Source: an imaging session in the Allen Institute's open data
# Noradrenaline axons and motor cortex track a reward that comes closer largely by chance

This mouse was meant to earn water by activating one neuron in its motor cortex. That neuron fired only occasionally and never became more active, yet the water kept coming, because noise in the neuron's optical signal was enough to nudge the spout forward. This turned a learning task into a different experiment: a thirsty animal waited while a reward approached in small, irregular steps that it hardly controlled.

Two parts of the brain followed that approach closely. Noradrenaline axons from the brainstem grew more active as the spout came nearer, and were already near their peak when the water began to flow. Among those axons, the cortex handed activity from one set of neurons to another, and more than a third of its active cells were suppressed. All measurements below come from one 29-minute session in one mouse. Results from other work and guesses are marked as such.

## The circuit and the task

Layer 2/3 of motor cortex combines sensory and other cortical input and passes it to the deeper neurons that command movement. It is threaded by thin axons from the locus coeruleus, a small brainstem nucleus that supplies the cortex with noradrenaline. In other work these axons follow arousal and movement (Collins and colleagues, eLife, 2023), and stimulating them speeds cortical plasticity (Jordan and Keller, eLife, 2023). They are therefore candidates for telling the cortex when to learn.

The mouse, a six-month-old female, carried a red calcium indicator, jRGECO1a, in cortical neurons that are presumably mostly excitatory. A virus aimed at the locus coeruleus put a green indicator, jGCaMP8s, into the axons of noradrenaline cells. Both indicators brighten when a cell fires. A two-photon microscope imaged a half-millimetre square of primary motor cortex, 197 µm deep, 19 times a second. It held 240 active neurons and 22 measurable stretches of axon, whose faint signals are pooled here. Axon calcium stands in for firing; noradrenaline release itself was not measured.

Each trial began with a tone, just after the spout had withdrawn to about 6 mm from its drinking position. Whenever one chosen cell, the conditioned neuron, was brighter than a threshold, it drove the spout forward, faster the brighter it was. If the spout completed nine steps within ten seconds, the next lick released water. In the published form of this task, mice feel the spout's progress with their whiskers and learn within minutes to raise the chosen neuron's activity (Daie and colleagues, bioRxiv, 2026). How much training this mouse had already had is unknown.

## The conditioned neuron did not learn

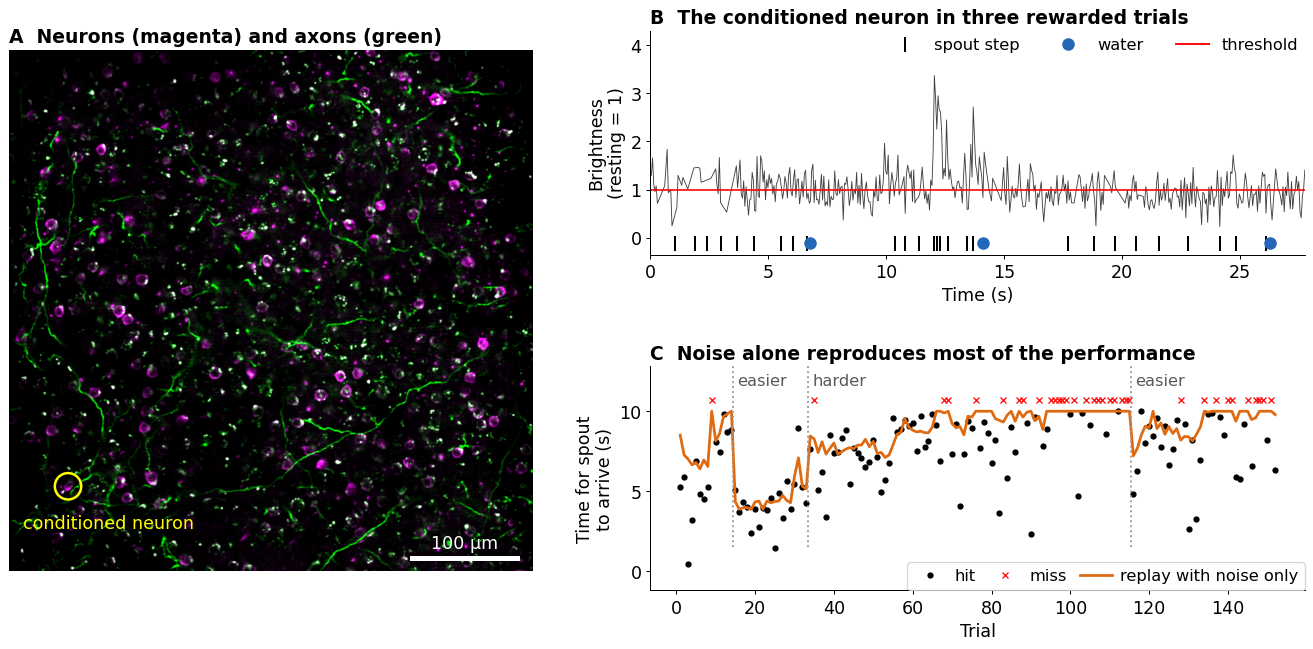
The mouse was rewarded on 118 of 152 trials, which looks like success. But the conditioned neuron did little to bring it about. In a minute of rest before the task it produced eight large calcium transients, each at least doubling its brightness. In the 29 minutes of the task it produced 27, about one a minute. Thirty-nine other neurons followed through both periods held steady on average, at 1.0 and 1.2 a minute. The cell may prefer rest, or it may have been chosen during an unusually busy minute. Either way, its activity during trials showed no trend across the session (rank correlation 0.07).

The threshold lay within the flicker of the cell's resting signal (panel B), as it does by design in the published task. Real transients did speed the spout, from 1.0 to 2.4 steps a second, but 79% of all steps came when no transient was detectable. Replaying the recorded signal through a version of the task's rule matched to this session gives 120 rewards. Replaying only its resting flicker, scrambled in time, still gives 102 (95% range 93 to 111).

Performance accordingly followed three changes of the task settings (panel C) and a slow fading of the whole image, which dimmed the resting cell by 36%. The mouse won 70 of the first 74 trials, then only 21 of the next 41 as the signal sank away from the threshold. One possible reason for the lack of learning is that reward depended too weakly on the neuron to single it out.

## Noradrenaline axons climb as the spout approaches

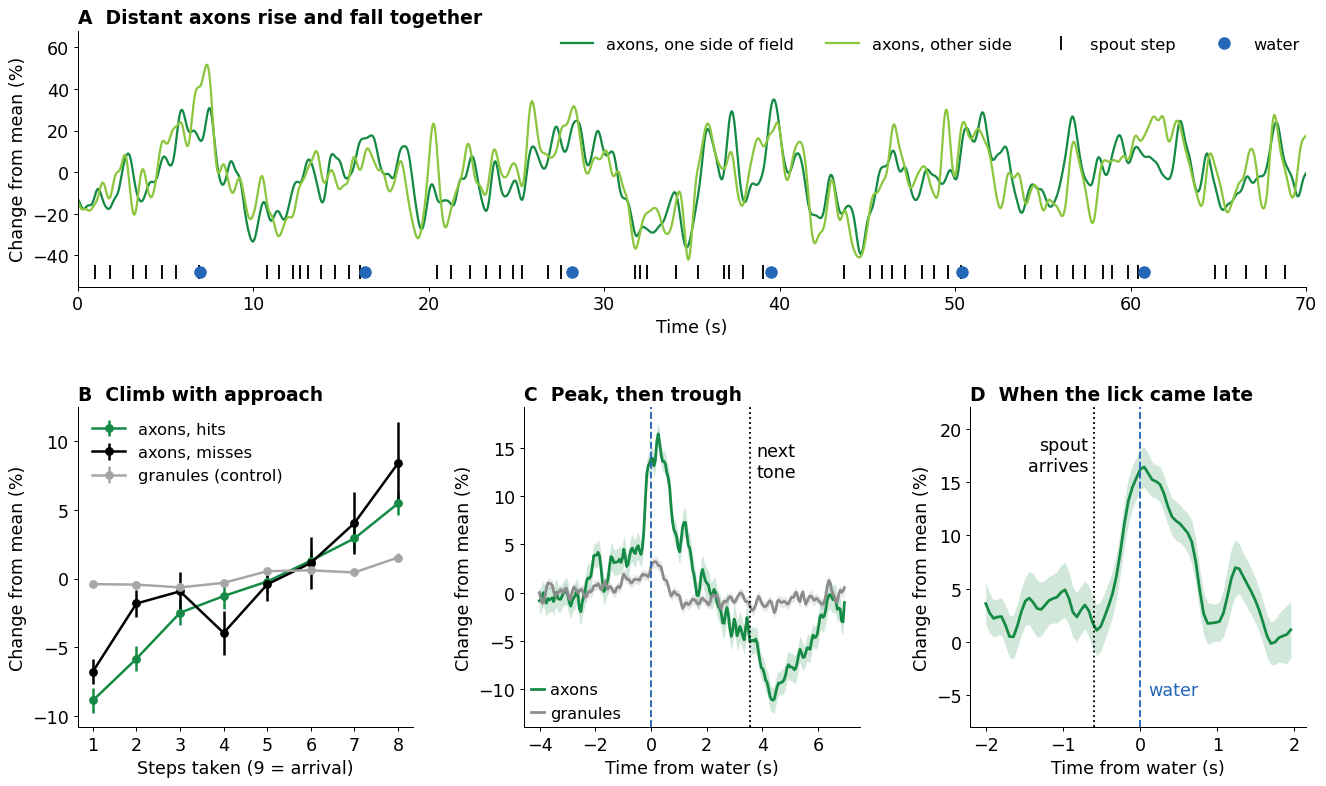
The axons were least active early in a trial, when the spout was far away. Their brightness stood 8% below its average after the first step, 6% above it after the eighth, and about 15% above it as the water came (panels B and C; shading and bars are standard errors). The swing from early trial to reward averaged 22 percentage points and was upward on 96% of trials.

The steps came at uneven intervals, typically 0.5 to 1.2 seconds, so nearness can be partly separated from waiting. At equal elapsed time, and with no tongue contact, each additional step added 1.0 point (95% interval 0.5 to 1.6). Each additional second at a fixed position added an uncertain 0.4 (−0.1 to 0.9). The climb was also present on misses, when the spout usually stalled one or two steps short and no water followed. It ran from −7% to about +8% on the 15 misses that reached the eighth step.

The axons behaved as one source. All 22 stretches swung in the same direction. Groups about 280 µm apart were as well correlated with each other (0.42) as were samples from within one side of the field (0.41 and 0.43). Some may be branches of the same parent cell, so this does not show that the whole nucleus fires in unison.

Thin axons are vulnerable to brain movement, and the brain did appear to shift in depth around each reward. Fluorescent granules in the same tissue, which should not respond to firing, typically changed by 13 points. But about as many dimmed as brightened, leaving a net swing of only 3 points, whereas the axons brightened together. Between half and four fifths of the axons' swing remained after allowing for movement; the lower figure also discards any real firing that accompanies movement. Light leaking from the red neurons could supply about 2% of the swing.

The climb is somewhat unexpected. In the hippocampus of mice running towards a reward, dopamine axons ramp up with nearness, whereas most locus coeruleus axons do not and instead anticipate movement (Heer and Sheffield, eLife, 2024). The two results may agree. For a mouse that must wait, a nearer spout means that it is nearly time to act. The ramp here probably reflects growing readiness to lick, although it could also reflect expected value.

## The axons rise before the water

After the last step the axon signal rose by a further 9 points, reaching half of that rise in about a quarter of a second. The mouse typically licked 0.3 seconds after arrival, and the average signal peaked about a quarter of a second after the water (panel C). On 35 trials, however, its lick came more than half a second late. On those trials the axons had reached their peak by the time the valve opened, and the water added nothing measurable (−0.1 ± 2.6 points; panel D). Across all rewards the further rise was 2.9 ± 1.5 points, so a small response to water remains possible.

The burst seemed to wait for the lick. On the 13 trials with the longest delays, over 0.7 seconds, the axons stood at less than half their usual height shortly after arrival, and reached full height only as the mouse licked.

Other events that might be expected to rouse an arousal system did not. The starting tone, which came as the spout withdrew, was followed by a slight fall, of 2.5 ± 1.3 points. The unsignalled deadline on misses produced no detectable change, and neither did the conditioned neuron's own transients.

This fits a system tied to launching the action more than to an outcome that has become certain. Once the spout had arrived, a lick always produced water. The session therefore cannot say how these axons would treat a surprising reward.

## The cortex passes activity from approach cells to drinking cells

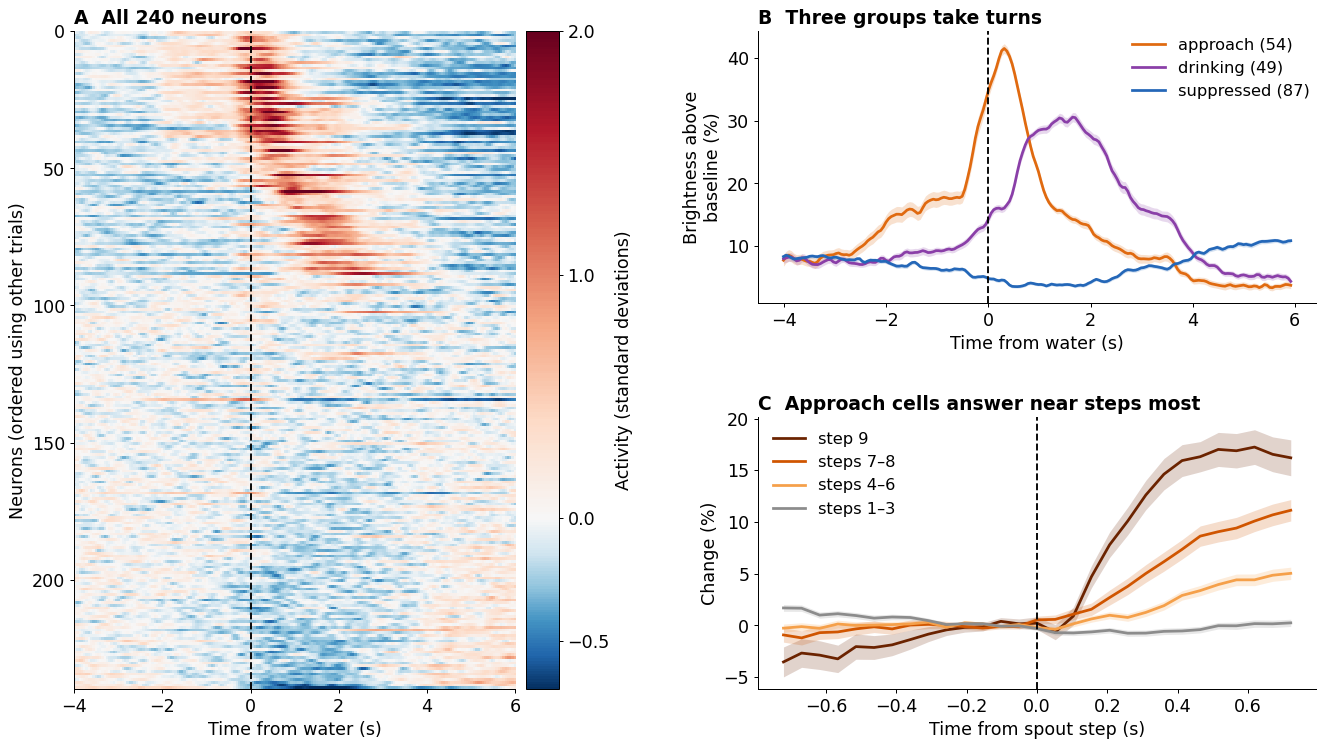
Compared with the early part of the trial, 103 of the 240 neurons (43%) were more active around reward and 87 (36%) were less active. The excited cells formed a sequence. Most peaked somewhere between 0.1 seconds before the water and 2.3 seconds after it, and they kept their order on separate sets of trials (rank correlation 0.81). It is convenient to divide the sequence at 0.6 seconds into 54 early "approach cells" and 49 later "drinking cells", although the boundary is not sharp.

The approach cells responded to individual steps, and the response depended steeply on where the step happened (panel C). The first three steps produced a slight dip of 0.6 points. Steps four to six raised their brightness by 2 points, steps seven and eight by 7, and the ninth by 15. Thus nine repeats of the same small movement produced growth where simple adaptation would produce decline. The gradient held for steps with no tongue contact, and for steps triggered outside the conditioned neuron's transients.

Much of this may reflect the mouse's own reaction to the spout. Nearer steps were also followed by larger shifts of the brain, a sign that the animal moved. And the approach cells peaked 0.3 to 0.4 seconds after the rewarded lick, whether that lick came promptly or nearly a second after the spout arrived.

After the water came, the approach cells fell from 39% above baseline to 18% within a second, while licking slowed only from 5.9 to 4.9 contacts a second. Over the same second the drinking cells rose from 16% to about 30%. Neither group simply counts licks. The approach cells probably take part in starting a reach of the tongue or an orienting movement, and the drinking cells in consuming the water or sensing it. Stronger whisker contact from a nearer spout could also contribute to the gradient. Licks that missed the spout went unrecorded, so these readings cannot be fully separated.

Behind the smooth averages, single cells were sparse. The median neuron produced 1.9 detectable calcium events a minute, and the middle 80% of cells ranged from 0.8 to 8. A typical event raised brightness by about 80%, and large isolated events fell by half within about 0.2 seconds. These are probably bursts, with single spikes going unseen. On any one reward 18% of neurons had an event, against 7% in an equal period early in the trial. Only 26 cells did so on more than half of the rewards, and the most responsive tenth of the population supplied 58% of the summed increase. A small dependable core was joined by a larger, shifting set of partners.

## A third of the cells fall nearly silent

The 87 suppressed cells look unimpressive in an average, because a sparsely firing neuron has little brightness to lose. Their event rates show a much stronger effect. On trials not used to pick them, suppressed cells fell from 2.7 events a minute while the spout was far away to 0.5 around reward, a drop of 83%. The decline began during the approach and lasted through drinking.

This was not produced by correcting for the glow of the surrounding tissue. Without that correction 66 of the 87 were still significantly suppressed, and the event rate fell just as far. Nor did the suppressed cells occupy a territory of their own. A neuron's nearest neighbour shared its class (excited, suppressed or neither) 39% of the time, against 36% by chance.

Early in the trial these cells were the busier population, with about 2.9 events a minute against 1.3 for the reward-excited cells. Waiting therefore has its own active pattern in motor cortex. A plausible mechanism for the switch is that the approach and drinking cells recruit local inhibitory neurons, which silence the waiting pattern. The suppressed cells might instead lose an input that is present only during stillness. No identified inhibitory cells were recorded.

## Axons and neurons share one axis of activity

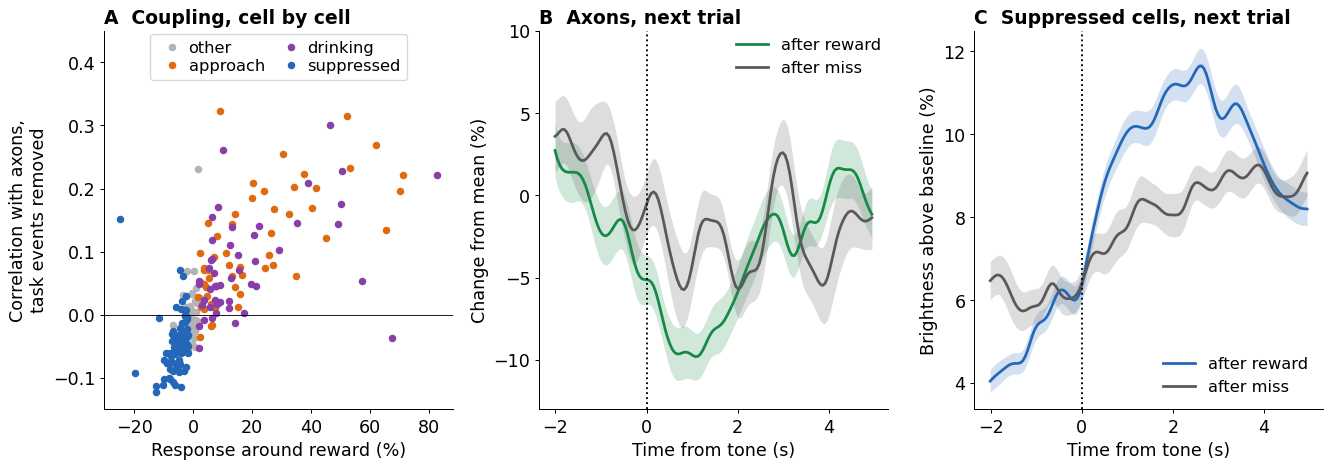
The axon signal correlated with the average activity of the neurons at 0.49. After allowing for the typical effects of steps, tones, water, licks and image motion, a correlation of 0.29 remained, where chance gave no more than about 0.04. The two therefore also fluctuate together in ways the task does not dictate.

These extra fluctuations had the same shape as the response to reward (panel A). When the axons were unexpectedly active, 39 of the 54 approach cells were reliably more active and none was less so. Of the 87 suppressed cells, 39 were less active and only three more so. Individual correlations were weak, with medians of 0.09 and −0.05 in the two groups. Yet a neuron's response to reward predicted its coupling to the axons very well (rank correlation 0.82). High axon activity thus accompanied a shift between two populations, with some cells going up and others down.

Two observations weigh against the axons directly causing that shift, without ruling it out. They had no consistent head start. In the shared fluctuations they led the excited cells by only 0.05 to 0.1 seconds and the suppressed cells by about 0.15, and after the last step the approach cells reached half their rise at 0.21 seconds against 0.26 for the axons. Lags this small could come from the different indicators, and noradrenaline acts through relatively slow receptors. Also, neurons lying close to a visible axon were no more strongly coupled than distant ones, although most axons were outside the imaged plane. More probably both receive a common drive tied to arousal or to small movements that were not measured.

## Reward leaves a trace for seconds, but little changes over half an hour

After a reward the axons sank to about 10% below average, some four seconds after the water, just as the next trial was getting under way. They recovered over the following two seconds. They also fell when the spout withdrew after a miss, so reward only deepened the trough. In the later part of the session, where hits and misses were mixed, the axons began a trial 7.7% below average after a reward and 4.0% below after a miss (panel B; p = 0.01).

The cortex carried the same history. After a reward the suppressed cells rebounded to 10.4% above baseline, against 8.1% after a miss (panel C), and the approach cells were quieter, at 3.5% against 6.5%. These differences held at equal spout position. Locus coeruleus cells are known to inhibit themselves after a burst, partly through their own noradrenaline receptors, which could explain the deeper trough. A mouse that briefly relaxes after drinking would explain it too, as might the longer pause that followed rewards (3.6 seconds against 2.0).

Over the whole session there was little adaptation. The axons' swing was 20, 24 and 20 points in successive thirds of the rewarded trials, measured against their slowly fading brightness. The approach cells' response, if anything, grew slightly, and the pattern of excitation and suppression across neurons was almost the same in the first and last thirds (correlation 0.95). Meanwhile the mouse became slower to collect its water, from a median of 0.17 to 0.51 seconds. Whatever slowed it, perhaps satiety or the poorer odds, did not weaken these responses.

## What the session suggests

In this mouse, noradrenaline axons and layer 2/3 moved together between two states. With the spout far away, the axons were at their least active and one set of neurons was busy. As it came near, the axons climbed, that set fell nearly silent, and a sequence of other neurons accompanied the first lick and the drinking that followed. None of this required much control over the spout.

A reliable burst in noradrenaline axons came with more than a hundred rewards, yet the one chosen neuron did not become more active. One guess is that such a signal can only strengthen activity that reliably comes just before it. Here the conditioned neuron was usually silent at that moment, while the approach cells were already responding strongly. Testing the idea would take the same recording with the threshold set clear of the noise, and with the face and pupil in view.

